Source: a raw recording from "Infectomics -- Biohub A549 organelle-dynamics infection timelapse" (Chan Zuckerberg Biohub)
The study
Live A549 human lung adenocarcinoma cells carrying fluorescent organelle reporters are filmed with light-sheet fluorescence and label-free imaging, with or without virus. For this marker the archive has 8 uninfected control fields (wells B1, B3) and 8 dengue fields (wells B2, C2).

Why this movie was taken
It is one dengue field (MOI 5, well B2) of that collection, not chosen for what it shows. Top panel: fluorescence; green is G3BP1, a cytosolic protein that gathers in stress granules. A magenta viral sensor is listed, but this well shows only background in it, so the cells appear to lack it; no channel reports which cells are infected. Bottom panel: label-free phase of the same field, one plane. 125 frames, 10 min apart, from 4.5 to 25.17 h after infection (taking the archive's 'hours post perturbation' as the first frame); virus was added before filming. 0.177 µm per pixel. Fluorescence is a projection that may not span the full cell depth, shown with gamma 0.7 and fixed contrast; the brightest parts can saturate. Bleaching, drift and focus are uncorrected. Fields of one well can overlap.

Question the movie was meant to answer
Do G3BP1 distribution and cell appearance change over these hours after dengue virus is added, and if so when and in which cells?

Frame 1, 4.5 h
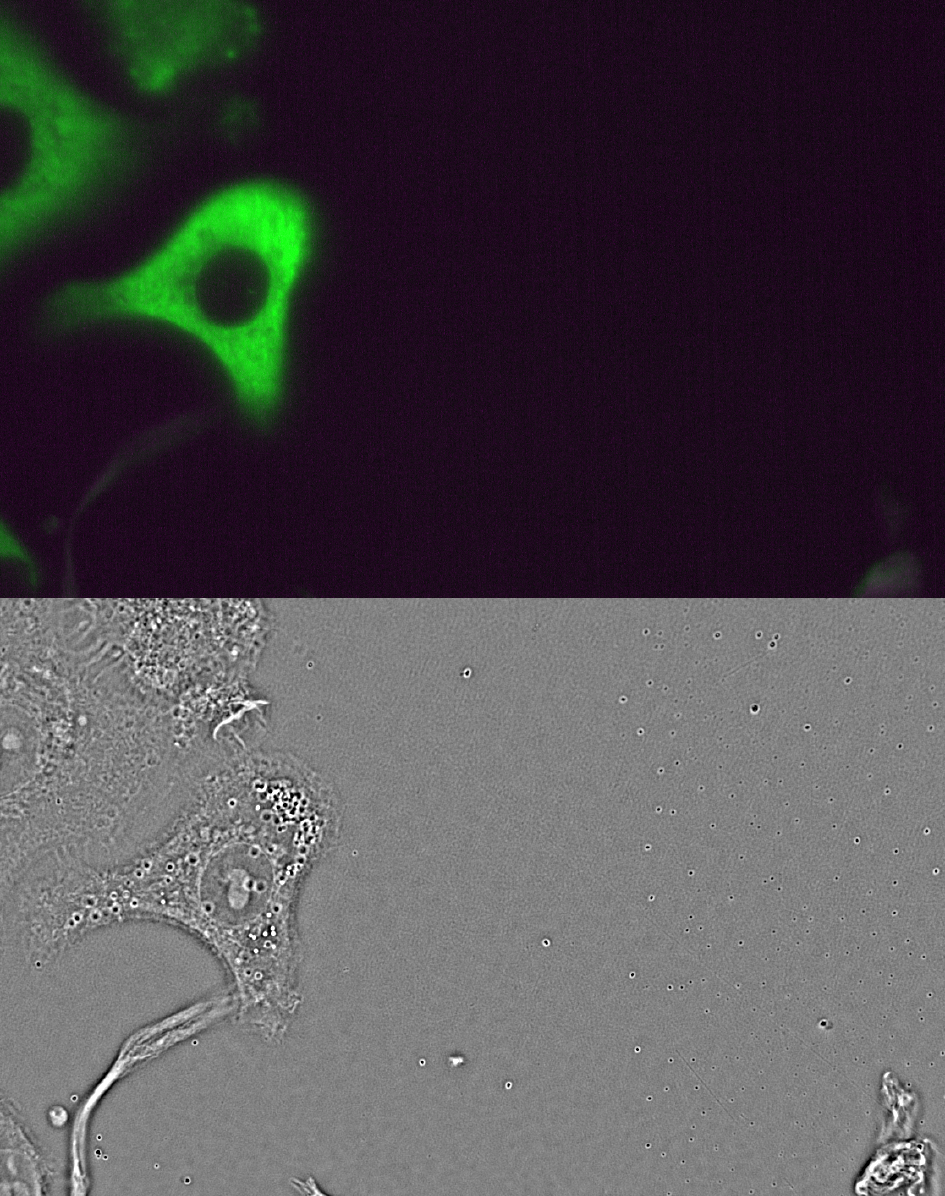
These A549 lung epithelial cells carry a G3BP1 reporter that shows whether the cytoplasm is forming stress granules. G3BP1 is an RNA-binding protein that normally stays dispersed. When translation initiation stalls, for example after eIF2α phosphorylation, mRNAs released from ribosomes bind it and the two condense into granules. Dengue's positive-strand RNA is translated and copied at remodelled ER membranes, and its double-stranded intermediates can activate PKR. In other work, though, flaviviruses often limit granule assembly, so a diffuse reporter would not rule out infection, and nothing here marks infected cells.

At 4.5 h the central cell looks unstressed by this measure: G3BP1 fills its cytoplasm without bright foci and is largely excluded from the nucleus, where phase resolves prominent nucleoli. The cell is spread and adherent, with three extensions and a free edge facing bare substrate. Small refractile bodies, probably lipid droplets or endolysosomal vesicles, cluster near the nucleus and along the extensions; their faint dark counterparts in the fluorescence fit organelles that exclude a cytosolic protein. The larger neighbour is dimmer but also diffuse, which may reflect lower expression or a different depth. The cell above it is coarsely granular, with a few bright G3BP1 spots; it may be stressed or dying, but so early this need not be viral.

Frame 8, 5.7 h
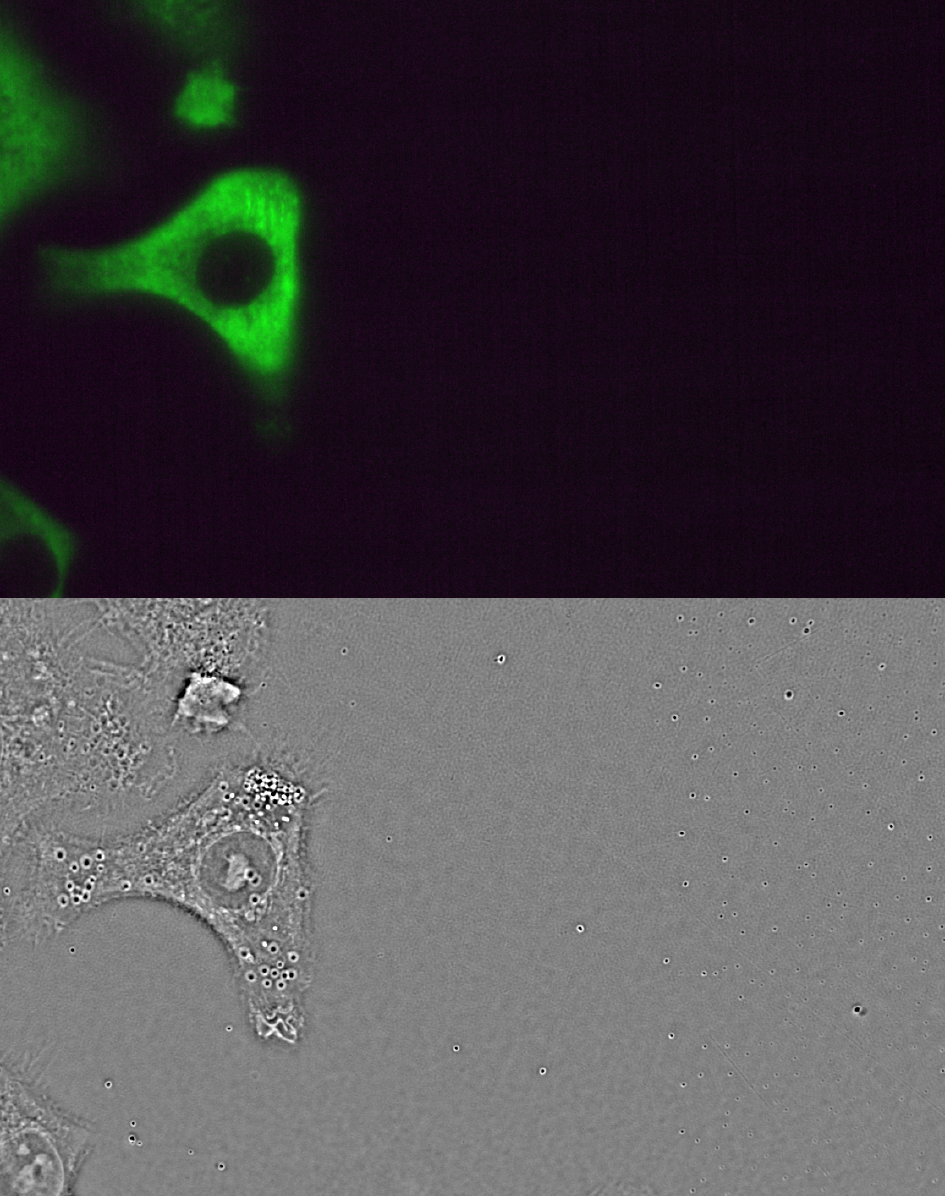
The central cell still shows no stress-granule response, but its cortex is actively remodelling. G3BP1 stays dispersed in the cytoplasm and excluded from the nucleus, while thin protrusions appear and withdraw at its corners. By 5.7 h the lower extension ends in a folded ruffle with little G3BP1, as expected of a thin, probably actin-rich edge. Relative to specks that look fixed to the substrate, the cell has shifted about 5 µm away from the open side, which fits ordinary slow crawling. Its refractile vesicles have regrouped more toward the three ends, probably by microtubule-based transport or as the cytoplasm thins.

The upper neighbour's edge folds, then gathers into a compact, refractile lobe. At roughly 9 µm, filled with G3BP1, this is probably a ruffle or retracting lobe of cytoplasm rather than a stress granule. Such edge activity weakens my suggestion that this cell was dying, and nothing here is specifically viral.

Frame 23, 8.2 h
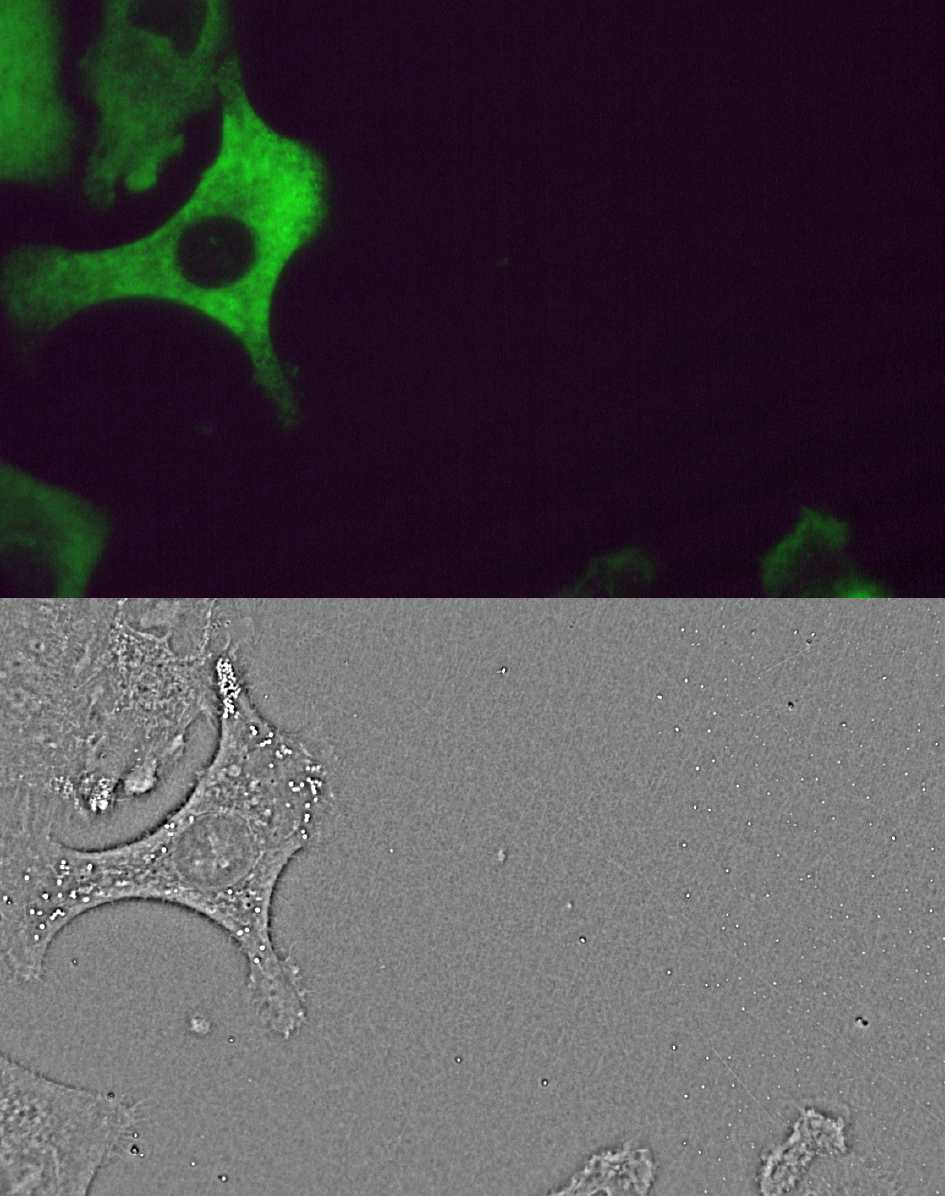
The central cell cycles between retraction and spreading without visibly forming stress granules. Its long arm toward the neighbours shortens and narrows by about 6.5 h, then broadens and re-extends from 7.3 h. Meanwhile its upper corner draws out into an arm that reaches the upper neighbour, with refractile vesicles packed into its tip. Between two anchored corners the free edge becomes deeply concave by 7.8 h, as expected when actomyosin tension pulls in cortex spanning adhesions. G3BP1 stays diffuse and largely nuclear-excluded; its slight dimming probably reflects a flatter cell, bleaching or focus. The brighter vesicles and fainter nucleoli at 8.2 h coincide with a phase focus change, so they need not be biological.

The upper neighbour's compact lobe shrinks by 6.8 h, and new finger-like lobes follow, supporting a dynamic ruffle rather than a granule. Ruffled edges of other cells reach into the bare area, one already transiently at 6.2 h. All of this fits ordinary motility; infection remains unresolved.

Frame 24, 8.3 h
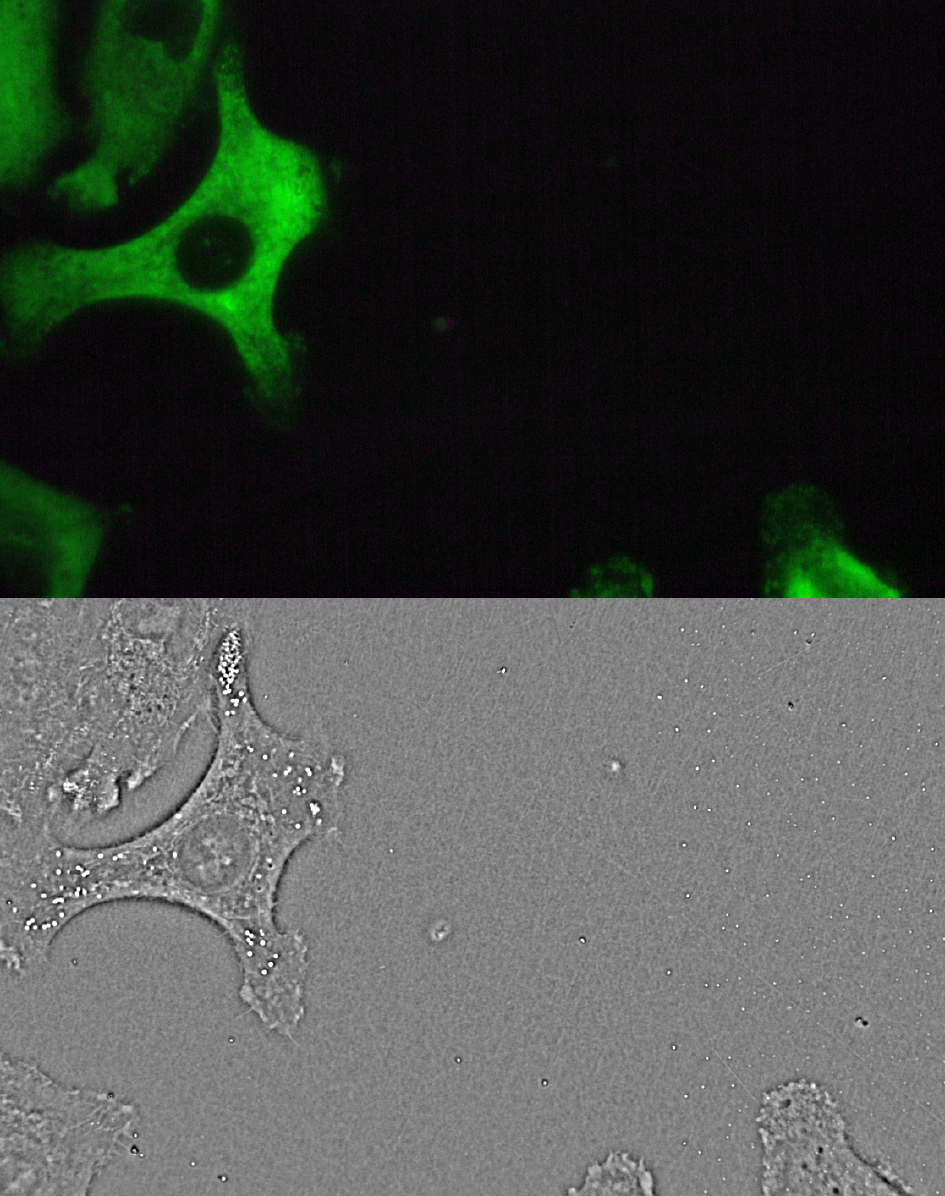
The cell reaching into the bare area from the lower right is spreading onto open substrate. Within ten minutes its crumpled, folded edge opens into a smoother, rounded lobe that advances about 4 µm, and G3BP1-rich cytoplasm brightens behind it. This fits actin-driven protrusion with thicker cytoplasm following, though part of the brightening could be a focus or depth change. The lobe's G3BP1 is dim and mottled, as expected in thin, uneven cytoplasm. The smaller edge beside it instead narrows and becomes knobbly. Its G3BP1 patches lie where phase shows a lobed rim, so they are probably ruffles rather than stress granules.

The central cell broadens its lower extension into a fan with vesicles at its base, raises a small ruffle at its free corner, and lengthens its upper arm slightly. Its G3BP1 remains diffuse. The upper neighbour's hanging finger has been replaced by a sideways lobe, again rapid edge turnover. The viral-sensor background falls across the whole field, including empty substrate, so it says nothing about infection.

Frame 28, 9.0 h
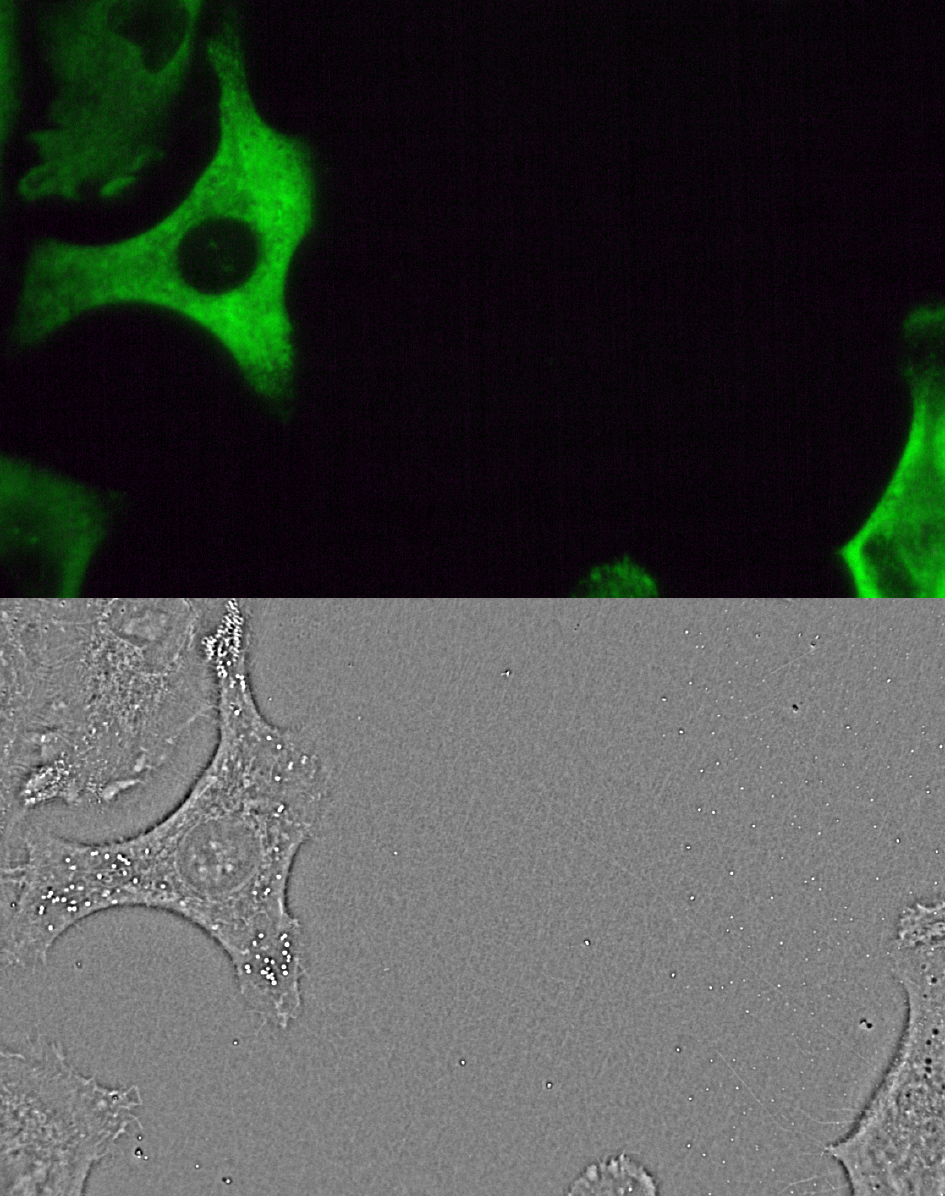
The lower-right cell abandons the lobe it had just spread and crawls in a new direction. By 8.5 h that lobe is gone, leaving a pointed corner, and a new ruffle has risen on its far side. From then to 9.0 h the new front, dim and crumpled in phase, advances about 33 µm, roughly 1.1 µm/min. G3BP1-rich cytoplasm streams in behind it, and a dark oval, probably the nucleus, comes into view. The old corner stays anchored, with thin strands trailing from it over the substrate, probably retraction fibres. The edge between the two is drawn concave, which fits actomyosin tension behind an actin-driven front. So the 8.3 h lobe was a short-lived probe, not lasting spreading.

The central cell pulls in its arm tip toward the neighbours, while cytoplasm fills its lower extension. Its G3BP1 stays diffuse, and the moving cell shows no granules either, so vigorous migration continues without visible stress-granule assembly; infection status remains unknown.

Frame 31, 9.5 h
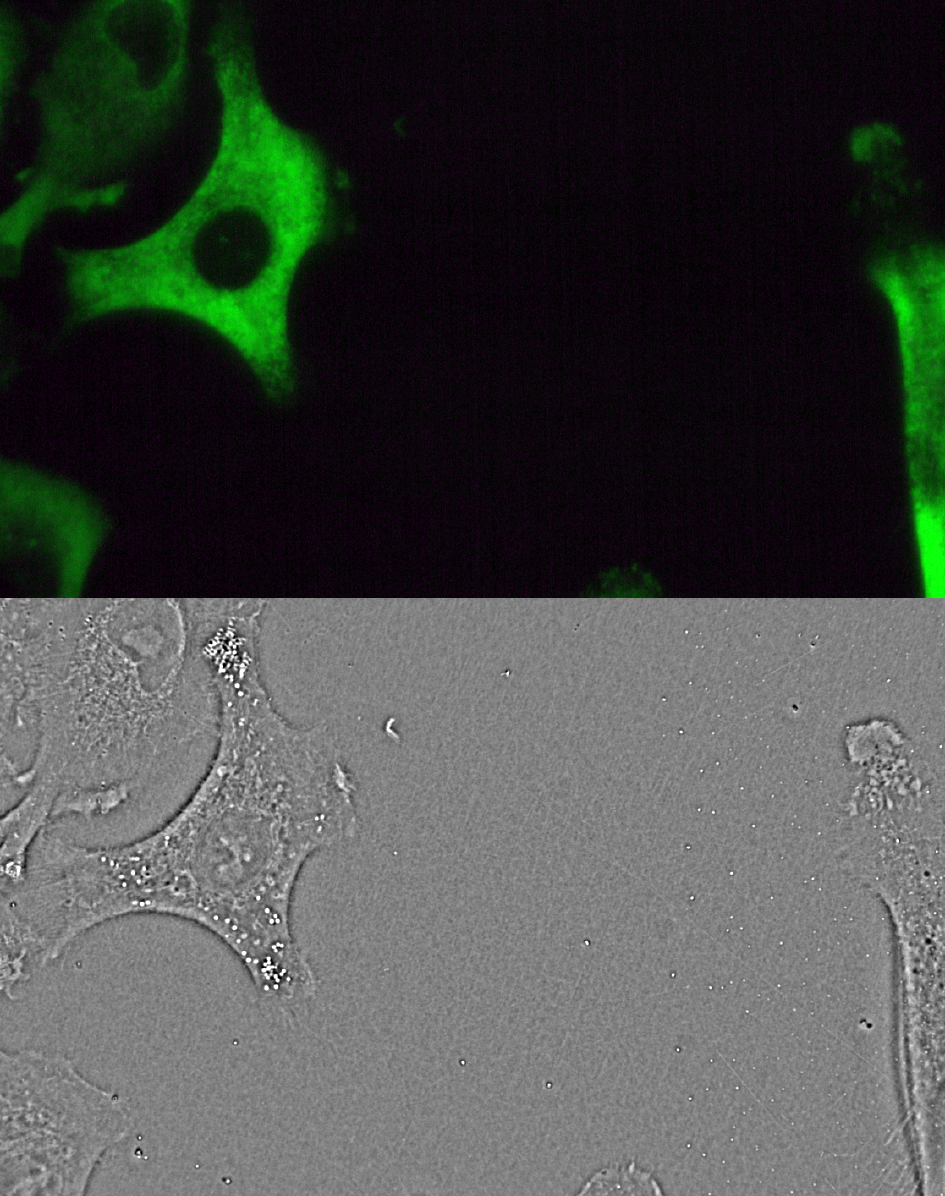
The lower-right cell completes a crawling step: its front keeps moving and its side anchor lets go. The front advances another ~32 µm at a steady 1.1 µm/min. By 9.3 h it has opened into a fan whose G3BP1-poor sheet lies behind a ruffled rim, as expected of a thin lamellipodium, and by 9.5 h this has folded into a knobbly tip. The old corner slips slightly, then releases between 9.3 and 9.5 h. The concave edge straightens as the cell elongates, leaving fine strands on the substrate, which supports the retraction-fibre reading. Bright G3BP1 at its trailing part probably marks cytoplasm thickened by contraction; the mottled front matches folds in phase, so granules are unlikely.

The central cell withdraws cytoplasm and vesicles from its arm toward the neighbours, leaving a thin sheet, while its nucleus shifts about 2 µm toward the open side. A ruffle at its lower tip extends and collapses within 20 min. Its G3BP1 stays diffuse.

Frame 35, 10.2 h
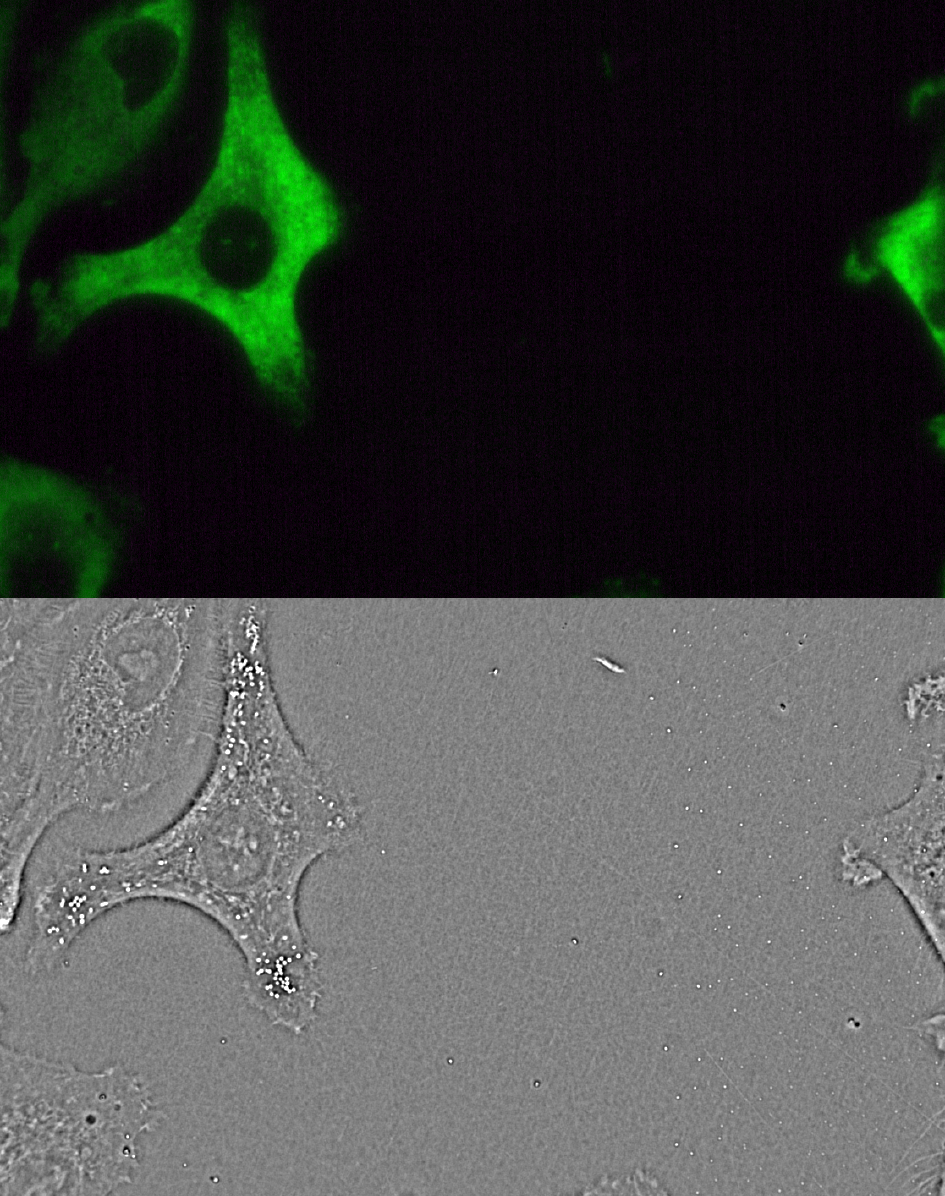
The far-side cell abandons the front it had driven forward and swings its body away from the open area. Its knobbly G3BP1-poor tip is gone by 9.7 h, leaving a blunt, thick end, so the folding at 9.5 h was probably the front beginning to collapse. The cell body then withdraws sideways and has largely left view by 10.0 h. The remaining corner stays bright, behind a taut edge, and by 10.2 h it raises a curled ruffle. Contraction with detachment of its side fits best, followed by renewed actin protrusion.

The central cell reverses its last withdrawal: vesicles and G3BP1-rich cytoplasm return to the tip of its arm toward the neighbours, its lower extension lengthens, and the packed vesicles in its upper arm spread out along it. Its nucleus moves almost 3 µm toward the open side, after allowing for field drift. The lower-left cell pushes out a ruffle that settles into a thin sheet. No persistent cytoplasmic G3BP1 granules appear, so infection remains unresolved.

